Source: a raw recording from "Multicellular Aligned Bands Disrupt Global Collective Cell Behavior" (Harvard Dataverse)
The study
The authors confine cells to small printed adhesive islands and study how they behave as a group. Here, primary pig aortic valve interstitial cells (type inferred from the paper; files are unlabelled) are on a circular collagen island, nominally 400 µm across, on a ~20 kPa polyacrylamide gel in standard medium (DMEM, 10% FBS).

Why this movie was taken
It is one of many untreated islands imaged about daily to document cells over culture days 1-4. Grey is 10x phase contrast, about 1 µm per pixel (inferred); no fluorescent marker is shown. Four frames: 0.0, 27.4, 50.8 and 80.1 h; day 1 is about 24 h after seeding. Per the paper, medium was changed every 48 h and a caspase dye (not shown) was added before imaging. The island was relocated and cropped each day, so position, focus and optical contrast vary; black margins lie outside the camera field. Illumination was evened by dividing by smoothed background, then one fixed contrast was applied. Single cells cannot be followed between frames.

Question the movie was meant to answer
How, if at all, do the number, shape and arrangement of cells on a confined island change over four days in culture?

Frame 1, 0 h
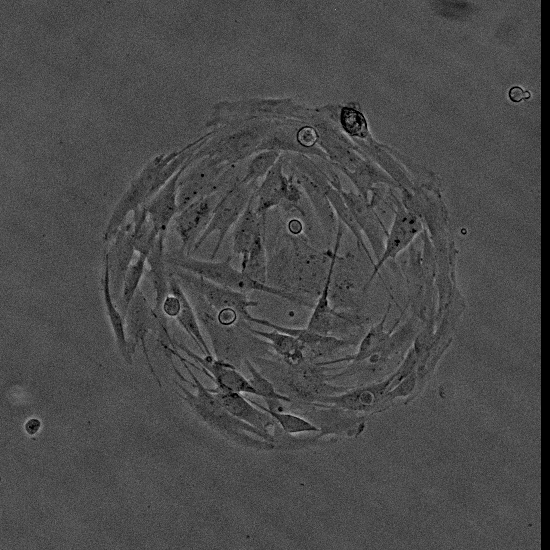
Valvular interstitial cells are the fibroblast-like cells that build and maintain the collagen matrix of the heart valve leaflet. They grip collagen through integrins and pull on it with actomyosin stress fibres, and in other work stiffness, tension and serum factors push them toward a contractile myofibroblast state. Here collagen is confined to a disc on a gel of about 20 kPa, far softer than plastic but stiffer than the roughly 13 kPa gels that activated pig valve cells elsewhere (PMC9472021). The cells can spread and pull only within that boundary, against the gel and one another. The experiment asks whether their number, shape and arrangement change over four days as they divide, die, remodel matrix or pull together.

About a day after seeding, the cells have attached and spread over most of the disc, though at the lower-left rim only a few thin processes reach across otherwise open ground. Those at the rim are elongated and curve along the edge almost all the way round, as expected when a cell cannot extend onto non-adhesive gel and orients along the boundary instead. Interior cells are spindle-shaped or triangular with long thin processes pointing in mixed directions, and the middle looks less densely packed, though very flat cells give little phase contrast. Bare gel outside holds only a few rounded, unspread bodies, so confinement is working. The few round bodies over the island could be dividing, dying or loosely attached cells; one frame cannot tell.

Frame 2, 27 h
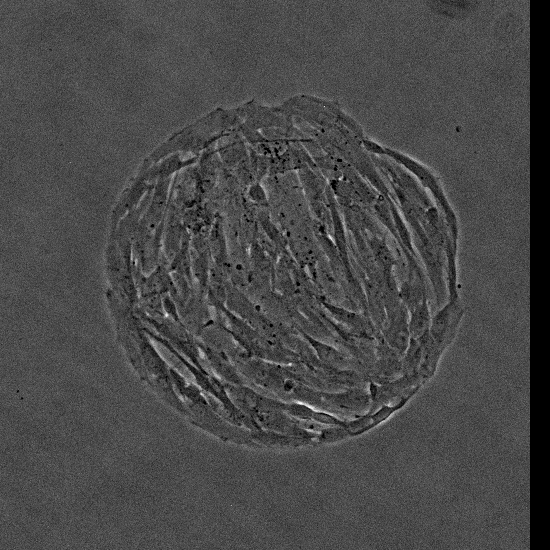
The cells have closed up into a nearly continuous layer. The sparse middle is now packed with slender, closely apposed cells, and the lower-left rim that only thin processes crossed before is filled, while the disc's diameter has hardly changed. Denser cover in the same area fits proliferation, since serum can drive these cells to divide. No division is visible, however, and further spreading, rearrangement, thicker cells or better focus could account for some or all of the gain.

Crowding has also brought order. Interior cells that pointed in mixed directions now lie side by side along one steep axis: on a scale where 0 is random and 1 is perfectly parallel, their alignment rises from about 0.2 to 0.7. Elongated cells typically align this way when neighbours limit their turning. Along the flanks these streams merge with the circumferential rim, but near the two ends of the axis cells already meet the edge more obliquely than a day ago, so the interior's order is starting to compete with the boundary's. Taut-looking bands of cells run along parts of the edge, with lens-shaped gaps behind some of them, perhaps contractile bundles carrying tension, although phase contrast shows neither actin nor force.

Most rounded bodies are gone, whether they spread, detached or washed away. The scattered dark granules could be vesicles, lipid or debris, so they are not evidence of death.

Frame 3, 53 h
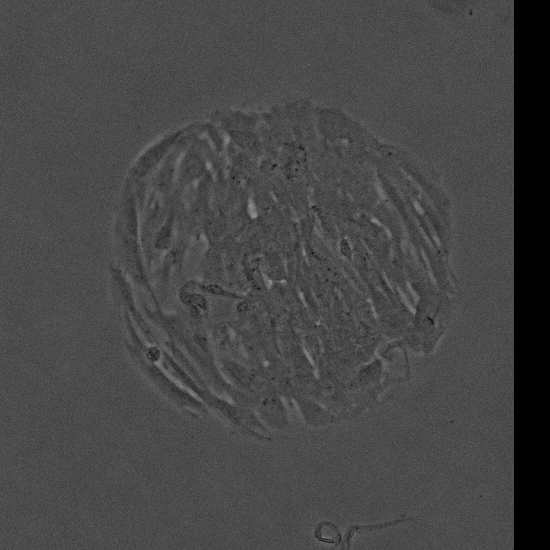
The community is still a confluent, aligned sheet, with interior cells as parallel as a day ago, but its grip on the boundary has become uneven. On the lower right, where a smooth band of cells followed the edge a day ago, the margin is now ragged and notched, with only a thin, veil-like flap outside part of the notch. Rim cells there have probably pulled inward or partly detached as contractile tension exceeded local adhesion. Weakening of the collagen coating or the death of a few cells could do the same, and without the caspase signal I can't separate these. The left and lower-left flanks and the upper right keep edge-following cells, so this is not a general collapse.

The rim's circumferential order has been lost on the lower right and also at the top, where the margin is only mildly scalloped and cells now meet it steeply. Loss of one rim band therefore cannot be the whole explanation. More probably the interior's shared axis now extends out to the margin at both ends, while flanks that happen to run parallel to it keep their edge-following cells. A few granular rounded bodies and a coiled strand lie over the left side; they could be dying or shed cells, or debris. Weaker contrast this day blurs cell borders, so fainter texture and fewer visible granules cannot be read as cell loss, and further proliferation remains unproven.

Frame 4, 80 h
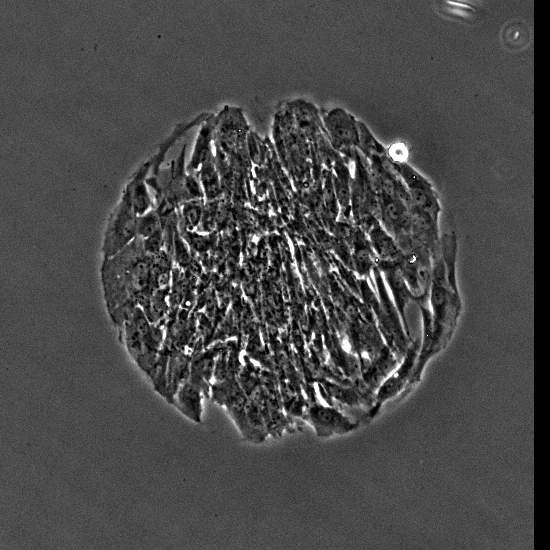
The rim is remodelling: cells lose ground in some places and regain it in others, while the community still fills roughly the same disc. The lower-right notch is now occupied by elongated cells curving along the margin, so collagen there probably still supports adhesion, which weakens coating loss as its cause. Meanwhile, sharp clefts some 30-40 µm deep have opened at the top, where the margin already dipped slightly, and through the formerly banded lower-left edge. Around these clefts and along the bottom the edge-following cells have given way to cells that point in and out of the disc, so the rim as a whole has almost lost the circumferential order it began with. Rat fibroblasts on printed discs also turn from circumferential to radial at the rim, and need contractility and cell-cell adhesion to do so (PMC8478414); a similar inward pull may act here. Slender rim cells bridge lens-shaped gaps at upper left and lower right, as expected when contractile cells stay anchored at their ends while neighbours pull away, although local death could also open gaps.

The interior remains crowded and keeps nearly the axis it took up at 27 h, with streams fanning toward the lower right but more mixed orientations on the left. Several flat margin cells show intact nuclei with nucleoli, arguing against widespread death among them. One bright round cell at the upper-right rim could be dividing, dying or loosely attached. Much sharper contrast prevents inferring increased cell number or thickness.

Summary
Valvular interstitial cells grip a collagen disc, pull on it and crowd against neighbours, so adhesion, contractility and the boundary together shape the community. At 0 h, spread cells curved along the rim around a sparser, mixed-orientation interior, with part of the lower-left rim still open. By 27 h they formed a nearly continuous sheet whose interior lay along one axis (alignment about 0.2 rising to 0.7, where 1 is parallel), with little change in diameter. Proliferation probably contributed to this filling, as spreading or rearrangement could, but no division was caught. The interior then kept nearly that axis to 80 h, while the rim steadily lost its circumferential order. At 51 h the lower-right margin was notched and cells at the top met the edge steeply. By 80 h elongated cells occupied that notch, clefts had opened at the top and lower left, and cells around them pointed in and out of the disc. Contractile tension exceeding local adhesion would explain this, but neither force nor death was measured.

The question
The movie answers partly. Arrangement changes most clearly: a sparse, mixed interior becomes confluent and aligned between 0 and 27 h and stays so, while the rim goes from circumferential to nearly unordered by 80 h and loses and regains cover locally. Shape changes in part: interior cells become slender and closely packed by 27 h, and several rim cells look broad at 80 h, though varying contrast limits comparison. Number may rise from 0 to 27 h, but cells were not countable, and later changes cannot be judged because borders blur at 51 h and contrast is much stronger at 80 h. Three companion untreated islands show what is general: interior alignment rises in all of them, but one keeps an ordered rim to 80 h, one loses much of it, and one opens large holes by 51 h and is a compact clump at 80 h. The causes remain untested.

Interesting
1. The 80 h clefts at the top and lower left lie near where interior streams meet the edge steeply, so tension may concentrate at stream ends. The companion island that tore and then clumped shows that these sheets can lose their hold altogether, and rat fibroblast sheets retract on soft supports (PMC8478414). Confidence is low to moderate, since gaps also occur on the flanks. Traction force microscopy with actin staining across many islands, with and without blebbistatin, would test this.

2. Cells occupy the 51 h notch by 80 h, suggesting that neighbours recolonise exposed collagen. I am fairly sure of the recovery, but not of its route: migration, re-spreading or division. Hourly imaging with labelled nuclei, plus collagen staining, would distinguish these.

3. At 80 h, broad, flat cells with clear nuclei line parts of the left and upper-right rim, beside slender interior cells. They might differ in contractile state, or simply have more room to spread. Confidence is low because contrast changed. Staining for α-smooth muscle actin, and measuring cell area by rim position, would test this.

